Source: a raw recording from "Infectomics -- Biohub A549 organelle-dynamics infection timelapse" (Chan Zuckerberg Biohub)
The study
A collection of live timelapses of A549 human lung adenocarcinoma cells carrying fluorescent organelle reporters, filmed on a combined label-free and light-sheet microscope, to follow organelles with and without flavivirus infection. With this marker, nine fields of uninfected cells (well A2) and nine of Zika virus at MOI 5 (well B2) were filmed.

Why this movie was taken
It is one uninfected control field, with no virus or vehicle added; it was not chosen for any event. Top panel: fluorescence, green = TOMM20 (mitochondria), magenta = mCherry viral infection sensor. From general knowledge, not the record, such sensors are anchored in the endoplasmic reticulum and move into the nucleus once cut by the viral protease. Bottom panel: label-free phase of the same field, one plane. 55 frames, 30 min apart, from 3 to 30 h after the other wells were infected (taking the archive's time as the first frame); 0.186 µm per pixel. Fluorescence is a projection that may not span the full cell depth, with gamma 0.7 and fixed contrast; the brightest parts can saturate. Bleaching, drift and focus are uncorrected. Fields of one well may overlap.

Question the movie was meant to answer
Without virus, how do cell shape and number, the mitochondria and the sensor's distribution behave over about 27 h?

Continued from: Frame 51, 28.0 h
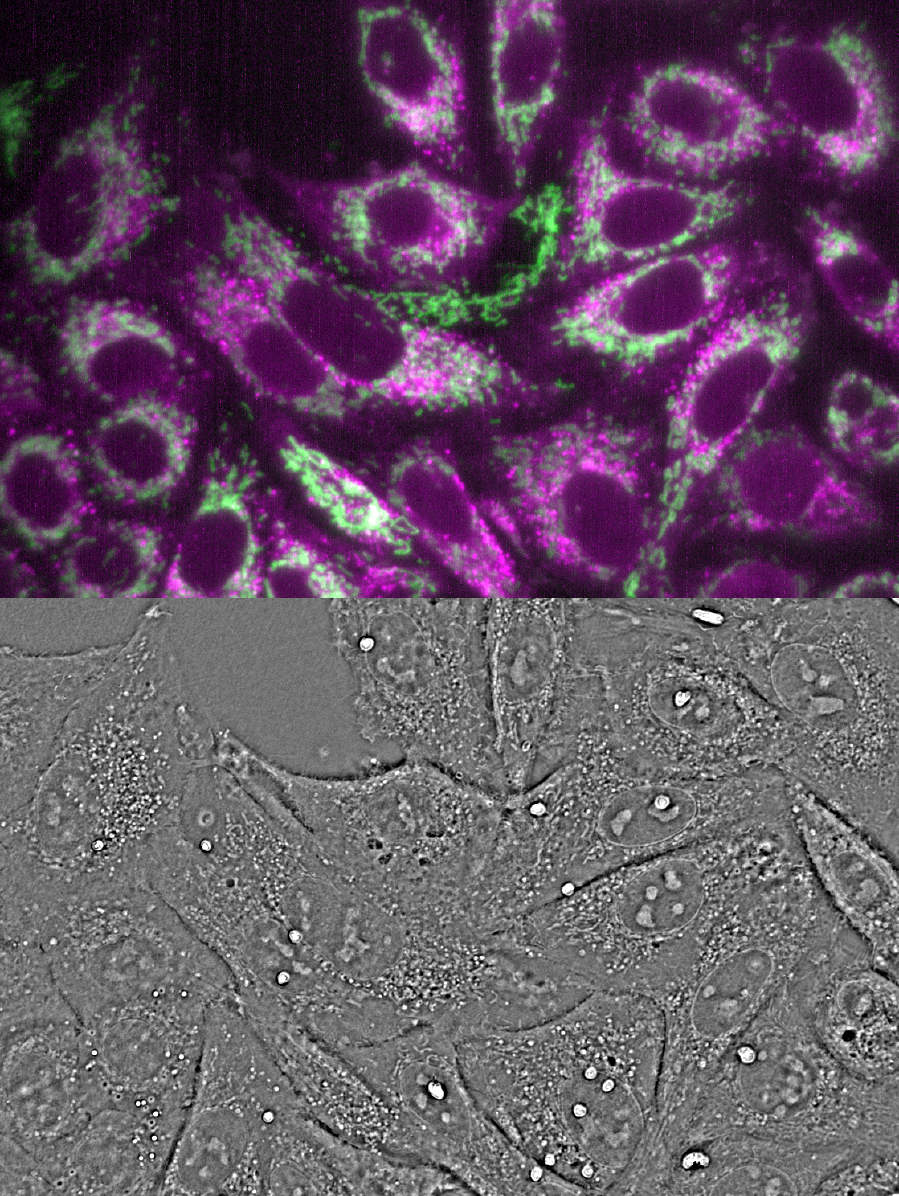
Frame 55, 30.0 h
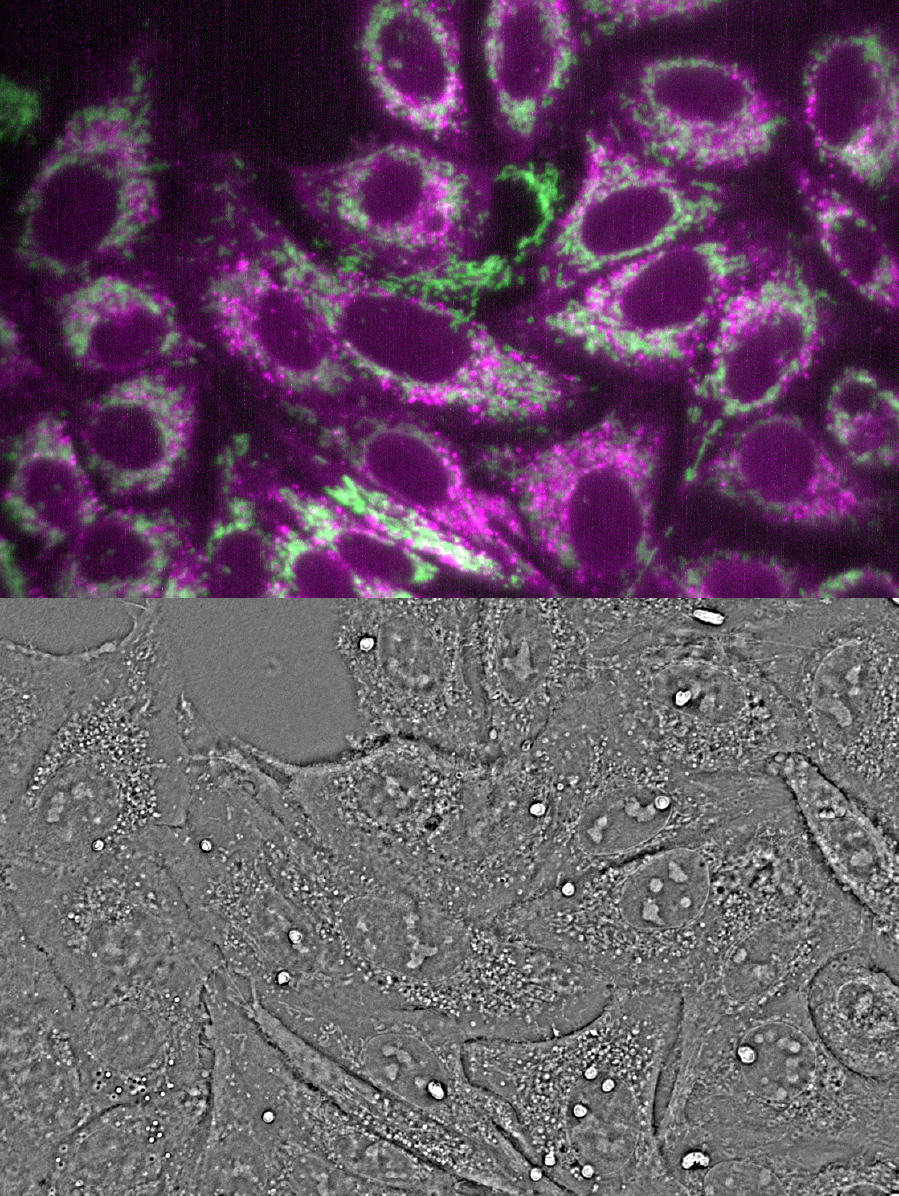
The sheet ends the movie in interphase, still reshuffling, with no new division or death visible. The two central cells slide apart: their nuclei stay pressed together through 29.0 h, then separate by 30.0 h with mitochondria and sensor puncta between them. That strengthens the case for crowding over fusion.

The elongated right-hand cell becomes more compact, its mitochondria leaving the tail and collecting around the nucleus, with a thin strand left behind. Rear contraction plus motor transport could do this. The sensor-poor cell's mitochondria curl around its dark nuclear region, while the narrow TOMM20-rich cell stretches further, squeezed between neighbours. A right-edge cell keeps the curved margin it has had since about 25 h, now more sharply outlined. Its nuclear outline and nucleolus stay clear, so it is a thick interphase cell rather than one visibly rounding for mitosis. The lower right nucleus born by 22.0 h still holds many small nucleoli, so that pattern is not confined to early G1 here.

Diffuse nuclear sensor and perinuclear puncta persist without a switch. Thus uninfected cells keep dividing and reshaping mitochondria for 27 h, and nuclear sensor signal must be read against this variable baseline.

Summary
A549 cells spread, migrate and divide to turn a subconfluent culture into a crowded sheet. The formerly compact cell flattened by 5.0 h, rounded its outline by 9.0 h without losing spread area, and was spindle-shaped by 22.5 h, showing flexible shape. After a probable first division at 5.5 h, divisions clustered at about 8–10.5 h and 22–24.5 h, with another at 15.0–15.5 h; about 16–21 h was quiet. Dividing cells rounded on retraction fibres while mitochondria became short pieces around the spindle region. At 15.0 h, separating chromosome bands and cortical mitochondria showed both daughters receiving a share. Respreading daughters regathered mitochondria beside the nucleus and usually rebuilt filaments within an hour or two, probably as interphase microtubules and fusion recovered. Between divisions, mitochondria formed caps, rings or strands as cells stretched and squeezed past neighbours. Most nuclei stayed diffusely sensor-positive, with perinuclear puncta. By 30.0 h cells filled most of the central gap, leaving some open substrate near the upper edge.

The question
The movie answers partly. Shape and mitochondria are clear: compare 3.0, 15.0 and 30.0 h. Cells change outline repeatedly, and their mitochondria remodel with division and crowding without visible collapse. Visible nuclei rise from roughly 15 to 25, with nine well-supported divisions, one probable one and no visible death, but migration across the edges and several rounded, cut-off cells prevent a growth rate. The sensor shows no sustained switch in any interphase nucleus, yet most nuclei carry signal throughout (3.0, 22.5, 30.0 h). Small changes over time cannot be trusted: both markers sharpen and brighten across the whole field between about 23.5 and 26 h, so depth or focus changed, besides bleaching. The size of a real switch is known from one Zika-infected field of the same experiment: its nuclei start as dim as these, but by 25–30 h many are several-fold brighter, some saturated. One uninfected field still cannot give well-to-well variation.

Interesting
1. Nuclear sensor returns within about an hour of several divisions. One right-edge daughter returned to the same low level its mother had, while one of the newest lower daughters started higher and fell by about a third between 24.5 and 25.0 h. Sensor or free mCherry may be trapped as the envelope re-forms; a rounded cell's thickness could also raise the signal. The return is fairly sure, its cause and decline unsure. The nearly black nuclei of the sensor-poor cell at 30.0 h and the dim cell at 11.0 h argue against simple background. Test with a nuclear envelope marker, an uncleavable sensor and mCherry immunoblotting.

2. Neighbours divided almost together at upper right (9.5–10.0 h), and divisions clustered again at 22–24.5 h. Shared ancestry or local conditions could align their cycles; chance is plausible with so few events. Test by lineage tracking with FUCCI over all fields, against shuffled division times.

3. The droplet-bearing cell divided at 24.5 h, and droplets lay over both daughters at 25.0 h, more in the upper. Stored lipid may be compatible with division and inherited unevenly. Division is likely; lipid identity and partitioning are uncertain. Test with BODIPY and three-dimensional imaging through mitosis.

